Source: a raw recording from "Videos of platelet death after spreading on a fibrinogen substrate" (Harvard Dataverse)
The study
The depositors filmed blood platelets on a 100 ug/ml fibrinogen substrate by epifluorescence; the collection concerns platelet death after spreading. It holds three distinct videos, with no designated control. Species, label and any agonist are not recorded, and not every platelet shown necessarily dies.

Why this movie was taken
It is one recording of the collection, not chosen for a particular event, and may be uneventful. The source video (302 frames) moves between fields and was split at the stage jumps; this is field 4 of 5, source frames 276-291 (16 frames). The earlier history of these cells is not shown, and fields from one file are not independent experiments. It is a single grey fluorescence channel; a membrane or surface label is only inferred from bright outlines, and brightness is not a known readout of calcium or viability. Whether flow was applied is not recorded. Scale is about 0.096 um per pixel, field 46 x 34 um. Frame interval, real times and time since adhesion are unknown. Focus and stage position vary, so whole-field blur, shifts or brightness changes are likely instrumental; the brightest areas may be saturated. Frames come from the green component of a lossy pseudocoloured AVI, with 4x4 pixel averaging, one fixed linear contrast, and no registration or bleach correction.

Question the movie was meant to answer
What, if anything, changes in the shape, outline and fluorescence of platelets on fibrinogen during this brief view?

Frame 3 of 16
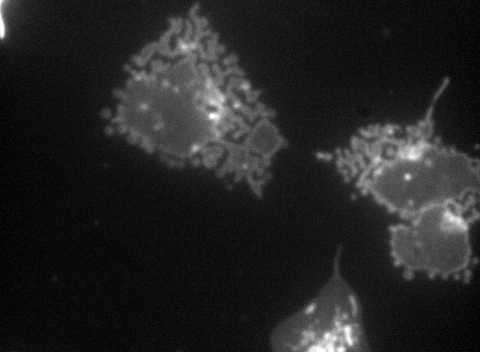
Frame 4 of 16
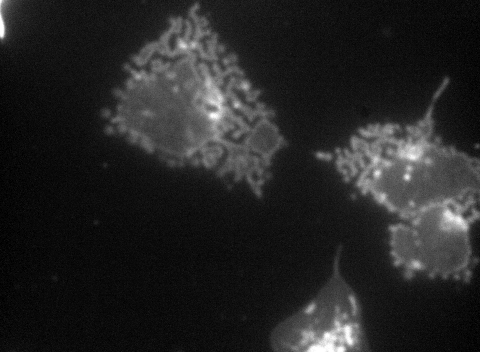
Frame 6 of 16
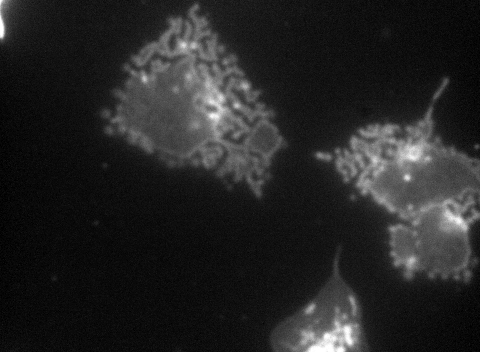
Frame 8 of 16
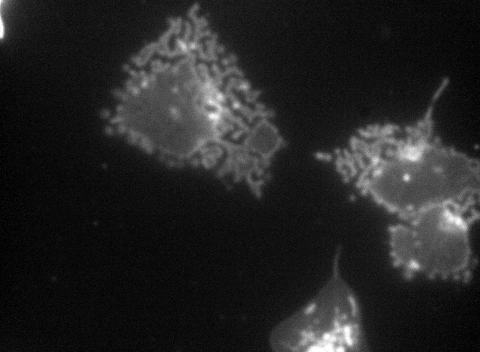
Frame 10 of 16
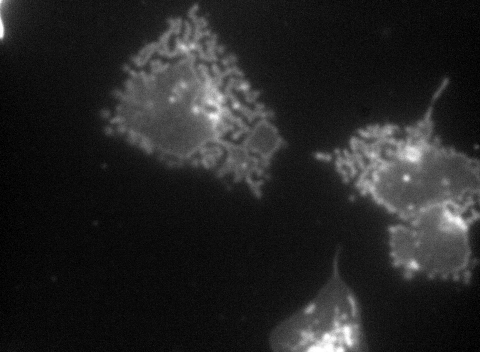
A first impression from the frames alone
Labyrinth of similar-width membrane strands, frozen in place around intact smooth sheets. Seen: the fringe is not a set of radial retraction fibres. It is a meandering, branching labyrinth whose strands and gaps have similar widths, with a repeat of roughly a micrometre or less by eye, and it ends abruptly at a rimmed smooth domain. The same texture recurs in separate platelets, and individual strands hold position from when focus improves to the end. Established: thin films and adherent membrane sheets can break up with a preferred spacing, and αIIbβ3 can pin membrane to fibrinogen. Inference: a spread sheet may have lost its cortical support and opened by an instability with a preferred wavelength (dewetting-like or pearling-like), then been arrested by adhesion. Active retraction would be expected to leave radial fibres and a smaller footprint.

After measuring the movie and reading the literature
One spread platelet suddenly becomes a membrane net
Two spread platelets here carry winding membrane nets that stay in place, and in another movie one of eight platelets changes from a smooth sheet into such a net between two consecutive frames without its outline shrinking, but the nets show no clear preferred spacing.

Several platelets on this fibrinogen surface consist of a smooth, rimmed sheet beside a winding net. Its cause, and whether these cells are dead, cannot be tested: label, frame interval and viability are unrecorded. The proposed preferred spacing was tested and not supported.

The description itself is right. In the main movie all four measured fringes, in two platelets, keep their pattern from frame 4 to 16 (correlation 0.80 to 0.92). The two tested are not radial. Strands match gaps in width, near half a micrometre, in two of four. Nets occur in four of five other movies opened, from two of three source videos.

The best evidence is in scippingflow_field1. There one of eight platelets changes from smooth sheet to net between frames 13 and 14. Correlation falls to 0.53 in it and stays at 0.89 or above in the six uninvolved platelets. The edge of a touching platelet changes over the same two steps. Blurring cannot explain it: the defocus needed to hide the net would have visibly softened three neighbours, which were equally sharp before. The footprint is kept (198.2 to 198.5 square micrometres), and the net lasts to the last frame (0.94). Thus a continuous sheet can become a fixed net, seen once.

Against a simple account, signal moves only partly as expected. The area outside the core loses 13 percent, but the core gains about twice that amount and the total rises 6 percent. Recoil into the core is plausible, not shown. Gaps stay brighter than background, so a thin layer may persist there. A time gap at the key step, flow damage or contact with the overlying body remain open.

Regularity is not shown. In none of eight net regions does the autocorrelation stand clear of matched noise, and synthetic wavelengths would have been detected. One fringe, after clipping bright granules, comes nearest to a hint. Strand width is close to the size of isolated specks, so equal widths may be optical.

My reading is an abrupt, irregular failure of an adherent sheet, with part of its membrane held on the substrate. Applying it to the main movie is inference. The nearest paper opened describes membrane footprints left by dying nucleated cells, which round into vesicles over tens of minutes. What remains new is a platelet net inside an unshrunk footprint, formed in one frame step. Next: film the transition with membrane, actin, calcium and phosphatidylserine labels, then electron microscopy of the same cell.

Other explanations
1. Focus or processing artefact for the event: under 3%. Defocus control above; the change is confined to one platelet and its neighbour's edge.
2. Filopodia or radial retraction fibres: about 7%. Non-radial in 2 of 2 fringes tested; in the event strands appear inside an existing footprint. Radial spikes do exist on other platelets, and slow edge retraction could make the unfilmed fringes.
3. A membrane layer persists across the gaps, with contrast from loss of the upper membrane, label redistribution or domains: about 20%. Gaps stay above near background (5th percentile 24, background 14, sheet about 35), which blur and haze would also give. Electron microscopy or interference reflection would decide.
4. Shear or contact damage as sole cause: about 10%. Flow is inferred from that file's name; the event lies under a bright overlying body, and the touching edge changes together with it. Nets also occur in the file not named flow.
5. Splice or time gap at frames 13-14: not excluded, and compatible with any of the above. Most other platelets dip to 0.89-0.95 from about 0.99 at this step, the stage shifts 0.6 px, and a new speck appears. "One frame" is therefore not a duration.

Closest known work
Nearest opened: PMC12528690 (passages). Dying nucleated cells leave an anchored membrane "footprint of death"; flat sheets round up into about 2 um vesicles over tens of minutes. Same: substrate-held membrane left at a site of death. New here: a platelet, a labyrinth inside an unshrunk footprint, one frame step, no rounding up.
PMC6591288 (passages): calpain-linked platelet death with fragmentation and 100-450 nm microvesicles. Differs: treated in suspension, no adherent net.
PMC6012506 (passages): procoagulant spreading, ballooning, microvesiculation on collagen. Differs: no net in passages read.
PMC5102442 (passages): pinned regions favour branched rupture of a supported double bilayer. Differs: artificial lipid and simulation.
PMC10877441 (passages): myosin inhibition; no net in passages read.
PMC5500533, PMC7281675 (not opened; search openings): living platelets adhering or spread on fibrinogen.

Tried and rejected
Preferred spacing: unsupported in 0 of 8 regions against matched noise, with a positive control. Equal widths as evidence of mechanism: rejected, 2 of 4 fringes and near blur limit. Radial fibres: rejected in 2 fringes. Focus as cause of the event: rejected. Closed signal budget: not obtained. My first draft said the event core saturates; a check finds no saturated pixels there, so this is withdrawn.
Data handling: 4x4 averaging and compression act on the whole field and could smooth strands or hide a thin sheet, but cannot make a net in one platelet only. Excerpting hides the main movie's history and may hide a time gap. Registration cannot produce it: the raw frames show it. Late drop in net correlation (0.73-0.79) is local drift, 0.94-0.95 after re-registration. Frame pairs 84 and 85 drop in every platelet, a whole-field disturbance, not an event. scipping_field2 tile changes are an 89 px stage shift; scippingflow_field3 frames 30-42 are disturbed. scippingflow_field2 and scipping_field5 not opened.

